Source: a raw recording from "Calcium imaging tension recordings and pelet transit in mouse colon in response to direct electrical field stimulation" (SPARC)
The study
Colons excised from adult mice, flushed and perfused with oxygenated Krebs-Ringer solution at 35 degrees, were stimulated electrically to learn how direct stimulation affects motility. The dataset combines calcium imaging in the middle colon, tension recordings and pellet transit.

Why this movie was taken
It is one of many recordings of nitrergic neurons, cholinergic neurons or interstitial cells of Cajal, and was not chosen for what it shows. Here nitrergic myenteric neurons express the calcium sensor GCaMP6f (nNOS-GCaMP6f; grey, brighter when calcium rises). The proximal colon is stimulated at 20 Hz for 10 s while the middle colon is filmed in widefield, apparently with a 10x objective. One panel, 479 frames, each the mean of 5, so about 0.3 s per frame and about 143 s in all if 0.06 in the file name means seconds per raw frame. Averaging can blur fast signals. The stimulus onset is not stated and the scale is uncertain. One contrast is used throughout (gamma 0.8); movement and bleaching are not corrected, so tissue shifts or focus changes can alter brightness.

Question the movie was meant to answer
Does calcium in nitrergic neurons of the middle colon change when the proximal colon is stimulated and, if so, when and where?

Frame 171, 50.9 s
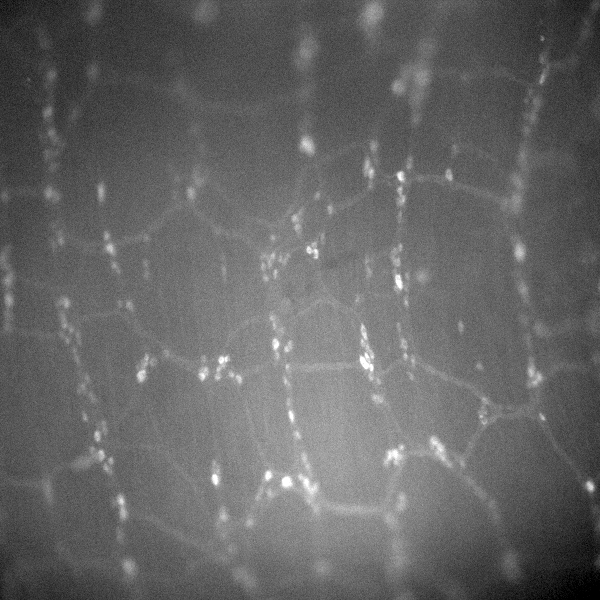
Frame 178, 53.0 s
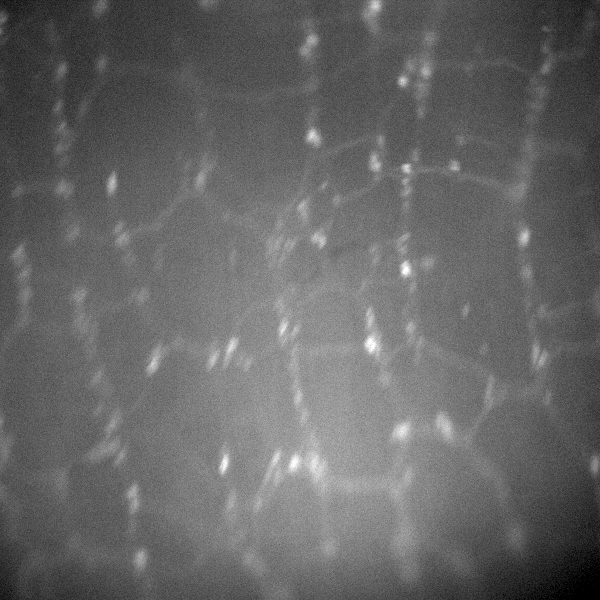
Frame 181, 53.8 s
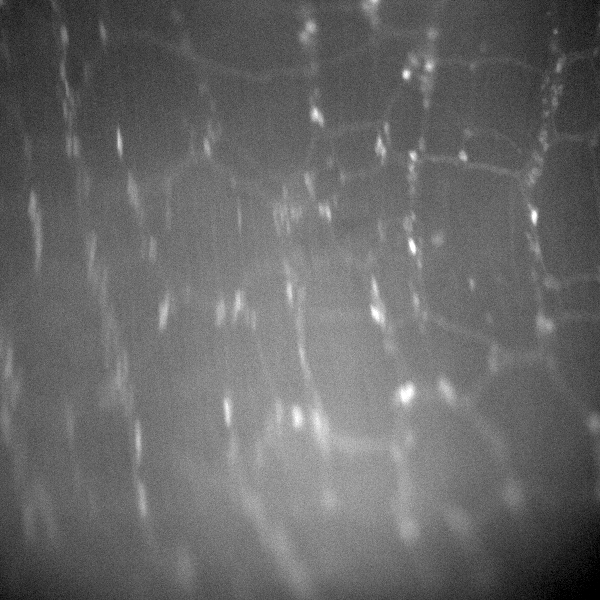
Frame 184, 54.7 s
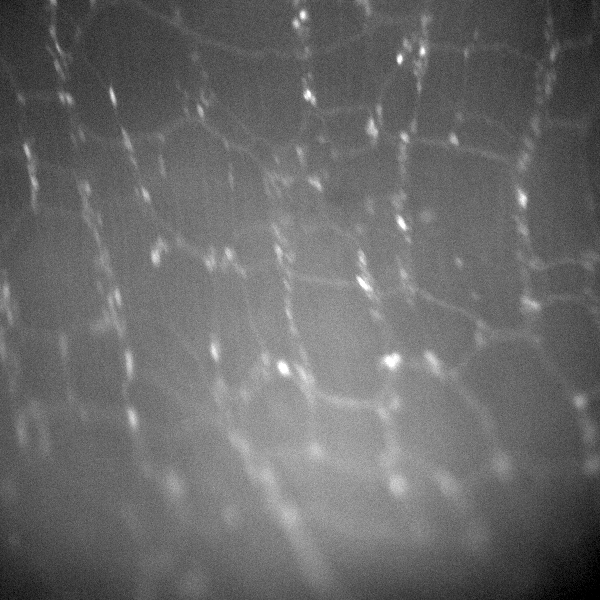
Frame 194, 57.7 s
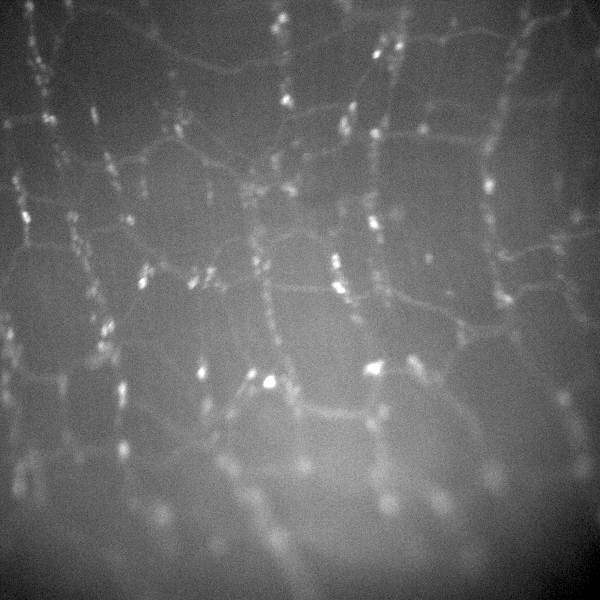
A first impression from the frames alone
Nitrergic neurons split into a silent majority and an active minority during the first contraction. After the shared response collapses, most cell bodies return to or below their starting level, while a minority stay at or rise to about twice theirs, often beside dim neighbours at the same focus. They are clearest at 64.6 to 65.2 s, when the wall is sharp and almost still. One chemically defined class is therefore doing opposite things in one ganglion during one motor event, which suggests subtypes such as interneurons versus motor neurons, or motor neurons to circular versus longitudinal muscle. Related work describes 'on' and 'off' nitrergic neurons (PMC11937701), so the split is not new; which cells belong to each class and how they are arranged is worth mapping.

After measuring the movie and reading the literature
Some nitrergic neurons stay bright while most quieten
In one recording of a contracting mouse colon, 78 of 134 measured nitrergic cell-like spots were at or near resting calcium while 22 were at least half again brighter, a kind of split that the same research group has already published.

Three decisive tests cannot be run: there is no calcium-insensitive reference channel, no repeat trial in the same field, and no staining or tracing of these cells. Cell identity and stability of membership are therefore untested.

Nitrergic neurons release nitric oxide, which relaxes gut muscle, so one might expect them to quieten when the gut contracts. Stimulating the proximal colon first drives most of this plexus together: the median spot reaches 1.83 times baseline, then falls to 1.06 just before the wall begins its large movement.

What follows is uneven. Among 134 cell-like spots of matched sharpness, 78 were at or below 1.1 during the contraction, 40 were below 0.9 and 22 exceeded 1.5. Neighbours diverged by more than 1.6-fold in 16 of 109 pairs, against 0 of 109 at the start and 3 of 109 at the end, and all 22 bright spots were back at or below 1.1 by the end. Bright cells beside dim, sharp ones can be seen. The observation stands.

Several measurements narrow it. Brightening correlates with sharpening (r = 0.51), though 19 of 134 remain bright after regression. Only 12 of the 22 clearly rose again after the stimulus response; 8 held level and 2 fell, so lingering stimulus calcium may explain part of the group. Nine of the 18 bright spots with a measured neighbour had a quiet one. Unequal responses also occur during the stimulus (22 of 109 pairs). The distribution is a continuum, not two peaks. Five-frame averaging and the fixed contrast cannot create divergence between neighbours, although clipping hides the true height of the brightest neuron.

Replication is weak. In one other nNOS movie, two of eight hand-tracked cells rose and two fell; in two others the contraction could not be registered well enough to judge.

The biology is published. PMC11937701, very probably the paper from this dataset, reports that 52.6% of nitrergic neurons shut off during neurogenic contractions and 39.6% switch on just after onset, with similar percentages in evoked contractions. It suggests inhibitory motor neurons for the off class and descending interneurons for the on class. PMC4639702 described the same division earlier with GCaMP3. The first reader's interneuron versus motor neuron idea matches that inference but is not shown here, and circular versus longitudinal targets cannot be tested.

Only the spatial layout is left as possibly new. Nearby spots are more alike than chance, even after linear sharpness correction (p = 0.0005), but optics in a single movie could produce this. I judge it a sound but known observation.

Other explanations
1. Focus or tilt. For: r = 0.51 between brightening and sharpness change; upper-field cells enter focus. Against: 19/134 remain above 1.5 after regression, 9/61 at the 3% match, and six bright spots had a quiet neighbour with matched focus change. Contributes; about 8% as main cause.
2. Persisting stimulus response in strongly driven cells, without a new contraction-phase class. For: 8/22 held their level at frames 170-175 and 2/22 fell; ratio correlates with stimulus amplitude (r = 0.34). Against: 12/22 rose more than 1.2x afterwards. Possible for about half of the bright spots; about 10% as the whole account.
3. Mis-registration onto a neighbour or fibre. Against: correlation 0.91-0.92 in the window and cells identifiable by eye. About 2%.
4. Circular- versus longitudinal-muscle motor neurons, or interneurons versus motor neurons, as the basis of the split: untested here. The paper suggests inhibitory motor neurons for 'off' and descending interneurons for 'on'.
Averaging, display and excerpting: five-frame averaging and one fixed contrast act on all cells alike and cannot make neighbours diverge; averaging can hide fast oscillations and motion blur can dim cells. Gamma was inverted before measurement; clipping underestimates the brightest cells. No projection is involved as far as the file description says.

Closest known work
PMC11937701 (opened) is nearest: same tissue, sensor, stimulus and on/off split, with motion-corrected traces over several animals, class sizes, somal size and GABA. In what I read there is no spatial map of membership; that is all that is left as possibly new. PMC4639702 (opened in passages): nNOS-GCaMP3 colon, where during spontaneous motor complexes a proportion of nitrergic neurons reduced their transients (consistent with inhibitory motor neurons) and others increased (likely interneurons). It differs in sensor and in using spontaneous events. Bayguinov 2010a, cited there, was not opened.

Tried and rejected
All 270 peaks without selection: rejected because fibres and cells entering focus inflate the largest ratios. My first reading that bright cells in general dip and rise again: narrowed, because only 12 of 22 rose more than 1.2x. Batch registration of other nNOS movies: the first run gave no output, the second had contraction-phase correlations of 0.49-0.61, so its percentages are not used; eight cells were hand-tracked instead. Spatial grouping: significant but not separable from optics in one movie.

